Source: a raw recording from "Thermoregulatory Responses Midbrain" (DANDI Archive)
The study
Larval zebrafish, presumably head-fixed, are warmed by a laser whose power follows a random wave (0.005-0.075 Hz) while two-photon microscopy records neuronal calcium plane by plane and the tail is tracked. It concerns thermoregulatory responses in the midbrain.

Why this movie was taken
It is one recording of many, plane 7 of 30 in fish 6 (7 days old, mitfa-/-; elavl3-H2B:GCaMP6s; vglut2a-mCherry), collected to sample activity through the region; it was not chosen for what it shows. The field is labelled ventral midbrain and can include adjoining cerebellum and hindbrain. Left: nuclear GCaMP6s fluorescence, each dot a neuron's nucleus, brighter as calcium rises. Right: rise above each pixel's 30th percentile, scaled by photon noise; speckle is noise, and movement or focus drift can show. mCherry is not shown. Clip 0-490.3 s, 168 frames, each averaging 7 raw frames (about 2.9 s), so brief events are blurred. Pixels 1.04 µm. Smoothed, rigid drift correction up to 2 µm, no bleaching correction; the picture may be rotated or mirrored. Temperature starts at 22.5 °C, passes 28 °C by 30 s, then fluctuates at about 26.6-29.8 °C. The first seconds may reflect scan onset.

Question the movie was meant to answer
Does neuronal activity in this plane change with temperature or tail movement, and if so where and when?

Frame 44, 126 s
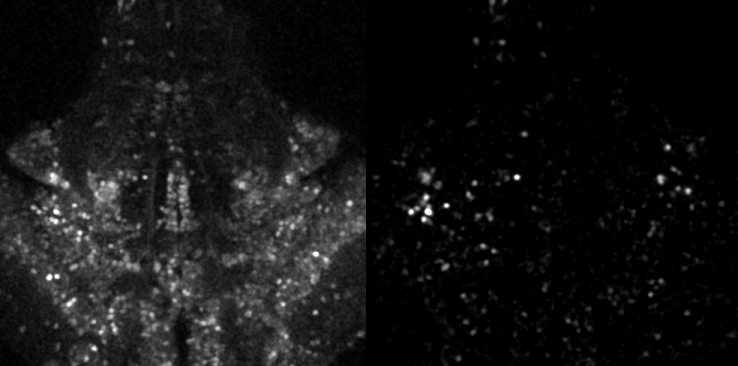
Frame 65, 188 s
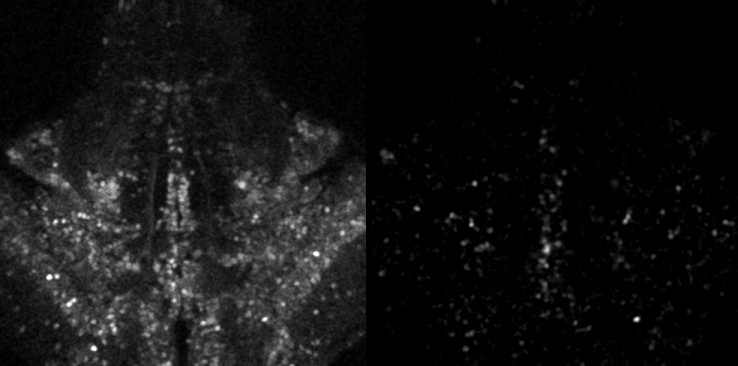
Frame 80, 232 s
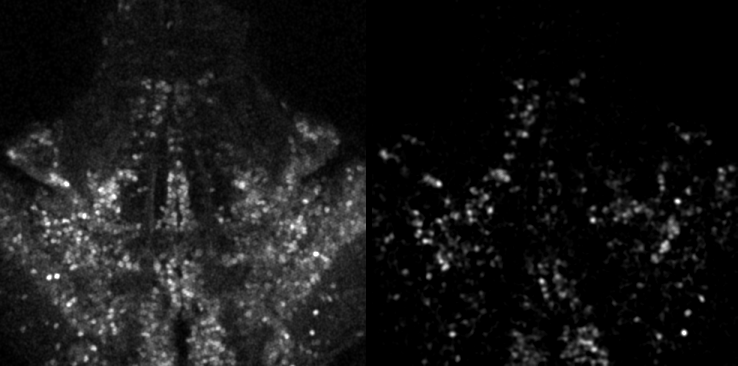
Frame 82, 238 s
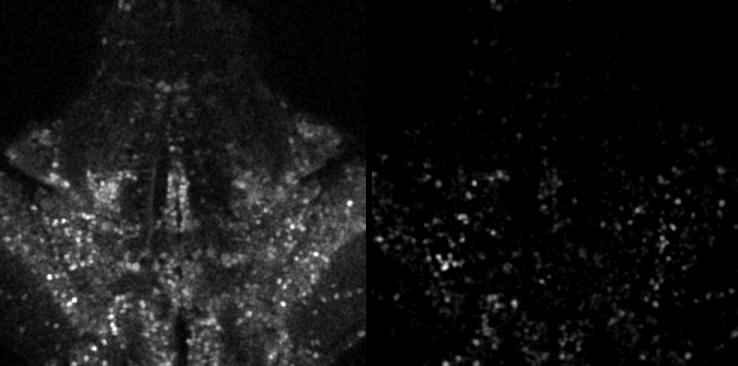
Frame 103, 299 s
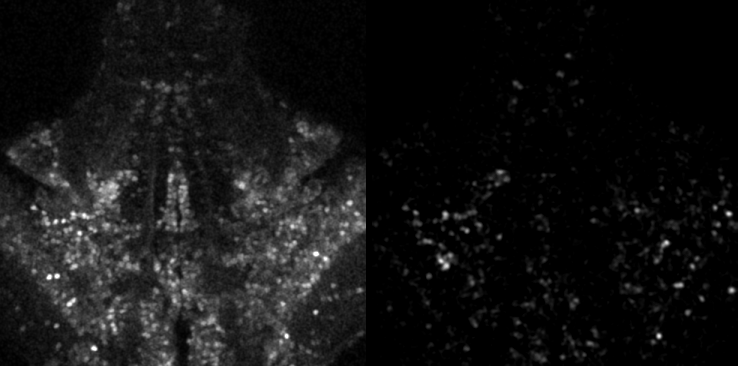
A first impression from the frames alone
A compact bilateral ensemble reports falling temperature, not cold, across the whole heat range. Seen: the same V returns in about the same arrangement in many bouts, including 117, 135-147, 214, 332, 349-364, 420-426 and 437-455 s. It fires near 29 °C during a small dip and is silent near 27 °C during warming. From the record analysis in the summary: 94% of its active frames from 59 s fall in cooling stretches, and most onsets come without an unusual change in the picture. Established: larval zebrafish hindbrain contains neurons sensitive to temperature and its change, so the class is not new in itself. Inference: the compact anatomy, the tight bilateral locking and the sensitivity to changes of a few tenths of a degree could mark a defined cooling-detecting nucleus.

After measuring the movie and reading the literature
A midbrain cell cluster signals cooling, not cold
In one young zebrafish, a tight knot of probably midbrain nerve cells and a weaker group on the other side brightened during or just after 12 of 13 spells of cooling, some of only a few tenths of a degree, whether the fish was near 27 or 29 °C, and stayed quiet while it warmed.

Three tests that the nucleus claim needs could not be run: constant temperature, the calcium-insensitive mCherry channel, and laser light without heat. A fourth, the same site in another fish, came out against it: 0 of 5 movies convincingly show the bilateral V. What follows concerns one fish and one plane.

Within that limit the signal is clear. Three neighbouring nuclei and two at the mirror position rise and fall together (cross-midline r 0.84-0.90). They follow falling temperature, not low temperature. Correlation with dT/dt is -0.82 at about 6 s lag, beyond all 5,000 surrogate stimuli. Cooling rate predicts held-out stretches with R2 0.63; temperature or a cold threshold gives 0.03 or less. The slope is similar in three bins from 26 to 30 °C. V bouts followed 12 of 13 cooling spells; the first was missed and the second weak, which no model here explains. Because lag-adjusted cooling windows cover 70% of frames, this count alone is weak. The reader's 94% holds at 6 s lag and is 61% with none. A 3-s adaptation fits almost as well, so 'responds to cooling' is safer than 'computes the derivative'.

Could processing have made it? The 30th-percentile baseline and display scaling affect only the right panel; my traces use the left. Averaging seven frames and smoothing blur time to 2.9 s and mix close neighbours, so they can inflate correlation within the V and add lag error, but cannot link the two sides or follow the stimulus. Decoding an 8-bit movie with gamma limits absolute amplitudes. Depth change is the serious candidate: a focus proxy correlates with V (-0.56 whole image, -0.27 on untuned tissue), and active and quiet images differ slightly. Yet V against cooling keeps r 0.68 after removing shifts, focus, mean and five components of untuned tissue. Tail movement correlates weakly and negatively.

Cooling-following groups as a class appear in four of five other fish beyond shift controls, but only two of those movies have shifts unrelated to cooling. Fish 18 has a one-sided group at nearly the same picture position that fails alignment. Other cells in this plane follow cooling too. The site beside tectal neuropil, probably tegmentum or torus semicircularis, is inferred from orientation.

The source, PMC10310322, already reports cooling-driven neurons, chiefly in forebrain, and cold-excited ones in mid- and hindbrain. New, if anything, is the compact bilateral grouping here. Whether the cells sense cooling or inherit it is untested.

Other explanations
1) Tuning to absolute cold: R2 0.01-0.03, bouts above 29 °C; under 3% as main driver.
2) Comparison with the last few seconds (3-s adaptation): R2 0.60 against 0.63, not separable from a rate signal; about 35% as the exact form. Adaptation of 10 s or more fits worse.
3) Depth or heating expansion: about 4%. Against it: partial r 0.68, shift SD 0.02 px, surround modulated 1.15-1.2x against 3.6x, scans stabilised against heating. For it: the focus correlations and image differences listed above. mCherry, the decisive test, is not available.
4) Response to laser light rather than heat: about 10%. Power and temperature are linked and there is no light control.
5) Movement: r -0.31 at most, negative; under 3%. Tail data are 10-s means, so brief links are blurred.
6) Chance: beyond 5,000 surrogates; under 1%.

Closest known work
Nearest opened: PMC10310322. Same data and same class of cell (first derivative, decreasing temperature). What is left as new: a compact, bilaterally locked group in probable midbrain, where the passages read name only a cold-excited class, its cooling class being forebrain-enriched. Haesemeyer et al. 2018, not opened (recalled id PMC6078794 not in the collection); the source cites it for neurons computing rate of temperature change. PMC10641456, abstract only: Drosophila larva responses to temperature change. Ten searches found no paper on a zebrafish midbrain cooling cluster, but also missed the 2018 paper, so absence is weak evidence.

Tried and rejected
Lateral drift; focus as full explanation; absolute temperature and cold threshold; tail movement. Fish 18 as a repeat of the site: raw coordinates agree within 3 px, but not after alignment. The dorsal movie as a clean repeat of the class, because its tissue edges look tuned. The 94% figure holds only with a lag near 6 s.

